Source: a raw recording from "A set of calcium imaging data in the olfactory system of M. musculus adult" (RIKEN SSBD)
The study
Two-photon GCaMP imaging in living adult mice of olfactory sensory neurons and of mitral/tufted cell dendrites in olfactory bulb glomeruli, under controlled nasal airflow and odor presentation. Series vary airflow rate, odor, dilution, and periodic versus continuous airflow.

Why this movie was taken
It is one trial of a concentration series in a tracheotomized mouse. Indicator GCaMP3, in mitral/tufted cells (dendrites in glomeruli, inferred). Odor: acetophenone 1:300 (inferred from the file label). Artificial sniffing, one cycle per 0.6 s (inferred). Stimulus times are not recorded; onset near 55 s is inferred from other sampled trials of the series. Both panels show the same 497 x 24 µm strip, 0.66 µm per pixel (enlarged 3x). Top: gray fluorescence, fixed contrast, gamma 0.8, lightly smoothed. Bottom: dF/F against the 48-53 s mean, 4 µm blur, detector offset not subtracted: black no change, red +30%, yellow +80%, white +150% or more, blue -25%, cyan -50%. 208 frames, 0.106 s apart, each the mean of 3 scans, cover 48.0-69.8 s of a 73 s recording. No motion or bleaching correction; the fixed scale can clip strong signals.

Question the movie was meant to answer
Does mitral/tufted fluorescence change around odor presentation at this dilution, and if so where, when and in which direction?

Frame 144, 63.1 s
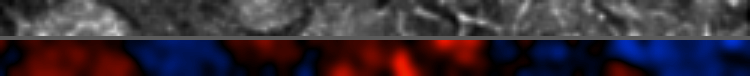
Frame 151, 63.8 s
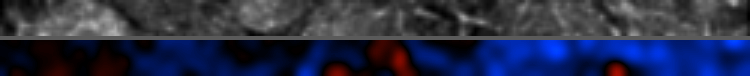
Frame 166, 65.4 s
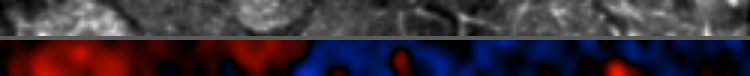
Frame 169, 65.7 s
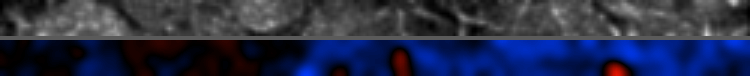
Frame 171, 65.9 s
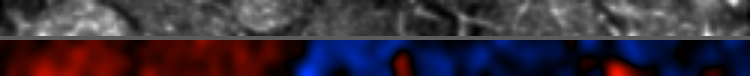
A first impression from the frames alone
A glomerulus with almost no airflow rhythm before odor becomes elevated and pulses late after odor. Frames: this stretch barely swings before odor, grows to about +42% during odor, drops to about -8% afterwards, then climbs above baseline and shows pulses near 66.0, 67.8 and 68.5 s of roughly +9 to +16%, beyond its pre-odor range. Its fate is opposite to that of the first responder although both were excited. Inference: airflow or residual-odor input may have gained strength through facilitation, or inhibition may have relaxed. Small amplitude and few clear cycles limit confidence.

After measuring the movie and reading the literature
Odor-excited glomerulus shows sporadic flashes after odor
After an odor ends, one glomerulus that had little airflow rhythm dips, climbs back above its earlier brightness and flashes three times, but a similar flash came before the odor, its airflow rhythm did not measurably strengthen, and its steady brightening is shared with nearby tissue.

This concerns one glomerulus (B) in one trial. What is missing comes first: no repeat or odorless trials, no inert dye, and no first 48 s, so the cause of what follows is untested.

Glomeruli pool input from one odorant-receptor type, and many follow nasal airflow. B barely does: its component at the 0.599 s cycle is 3.2%, against 14-17% in the 5 other regions. During acetophenone it builds over several cycles to about +100% with a 20-23% rhythm. After offset it drops to -25%, recovers, and averages +18% late. The first responder D falls to -34% and loses its rhythm. The reader saw these opposite fates correctly.

Three post-odor pulses, at 66.0, 67.8 and 68.5 s, fill B's outline; 2 of 3 spare the neighbours. Drift is at most 0.15 pixel apart from one failed fit, and averaging 3 scans cannot create a pulse in one glomerulus only.

The reader's meaning is not supported. A similar transient precedes odor at 49.8 s, and detrended maxima are alike, 20.1 before and 22.1 after. A higher rate is not shown (1 in 7.3 s, 3 in 4.5 s; p 0.16-0.73 across thresholds). The pulses are not a strengthened airflow rhythm: post-odor lock-in is 5.5%, with 6.6 and 6.0% at other frequencies, whereas a 10% injected rhythm is detected. Outside events B is at +11.9%, A +12.9%, C +11.7%, so the steady rise is regional and may be optical, vascular or neural.

Against my reading: post-odor cycle-flank contrasts reach 14-17 points, above all 55 pre-odor ones (largest 10.8); spread is larger after odor (8.1 against 6.1); B's rise is smaller than its neighbours' in absolute units; and event phases lean towards the odor-driven phase, without significance (p=0.10). An excitability change therefore stays possible. Residual odor is less likely, since the signal fell below baseline first.

I judge occasional spontaneous glomerulus-wide transients, resuming after a trough, the best account (about 0.6). Their burst nature is inferred. Excerpting is a real concern: more pulses may lie in the unseen 48 s.

The nearest opened paper, PMC8059884, reports facilitating and suppressive courses across mitral/tufted glomeruli; PMC13116878 reports variation in basal and airflow-driven activity. What remains is 3 post-odor pulses in one glomerulus. The probable source, Iwata et al. 2017, could not be read.

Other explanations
1. Odor-induced rise in excitability or rebound that raises pulse rate or size (relaxed inhibition). For: 3 after against 1 before; larger cycle-flank contrasts after. Against: rate p 0.16-0.73; equal detrended maxima; B was excited rather than suppressed during odor. About 0.2.

2. Residual odor drive. For: B is odor-excited; the 4 event phases (333, 5, 2, 85 degrees from A's peak) average 13 degrees, near the odor-driven +32 degrees, but Rayleigh p=0.10. Against: B first fell to -25%, and strongly driven D is below baseline. About 0.08.

3. Strengthened airflow input. For: nominal lock-in rise 3.2 to 5.5. Against: off-frequency and short-window controls; A and C rhythms unchanged. About 0.05.

4. Focus tilt, motion, hemodynamics or neighbour bleed. Plausible for the shared +12% (about 0.5 for that part). Unlikely for the pulses: B outline, drift at most 0.15 pixel, other regions explain 7-9% of B variance; but the third pulse is partly shared with A and C. About 0.07 for the pulses.

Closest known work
Nearest opened: PMC8059884 (passages). Same: glutamate and calcium signals on mitral/tufted dendrites show facilitating, adapting and suppressive courses over repeated inhalations, with slowly increasing responses in weakly responsive glomeruli at high concentration, like B's build-up during odor. Differs, and left as new: sporadic glomerulus-wide transients after offset, not described in the passages read. With 3 events this remainder is small.

PMC13116878 (opened, passages). Same: glomeruli differ in basal and airflow-driven activity; it cites Iwata 2017 for airflow-responsive mitral dendrites in 80% of glomeruli, so one with little rhythm is expected. Differs: basal maps in awake mice.

PMC7378796 (opened, passages). Same: respiration locking varies between bulb neurons. Differs: not about odor aftermath.

PMC3610170 (opened, passages). Same: GCaMP2 mitral/tufted glomeruli; offset responses can come from sniff bursts. Differs: airflow here is artificial (inferred in the record).

PMC3778317 (not opened, abstract): basal forebrain stimulation raises M/T spontaneous activity for 2-35 s. PMC4585128 (not opened, abstract): habituation after a 30 s odor. PMC11908152 and PMC4219419: offset and rebound terms gave no match.

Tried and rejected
Saturation: 0.03% of gray pixels. Repeated frames: smallest frame-to-frame difference 6.3 gray levels. Drift: at most 0.15 source pixel, one failed fit. Neighbour bleed: B correlates 0.15-0.25 with A, C, E, F and -0.33 with D after odor. Single bright process: 4 sub-regions of B behave alike. Rhythm gain: off-frequency, short-window and injected-signal controls. Raised rate: p 0.16-0.73. Phase locking of 4 events: p=0.10.

Processing: averaging 3 scans (0.106 s) gives about 5.7 samples per 0.599 s cycle, enough to resolve the rhythm, and the same frames show it in the 5 other regions. The 48-53 s baseline contains the 49.8 s transient and a slow decline in B (cycle means +8 to -10), so the zero level is arbitrary by several percent. Cutting the recording to 48.0-69.8 s can make pulses look absent before odor; this excerpting is a real risk. Undrawn detector offset affects absolute percentages. The thin strip cannot show whether pulses extend beyond it.

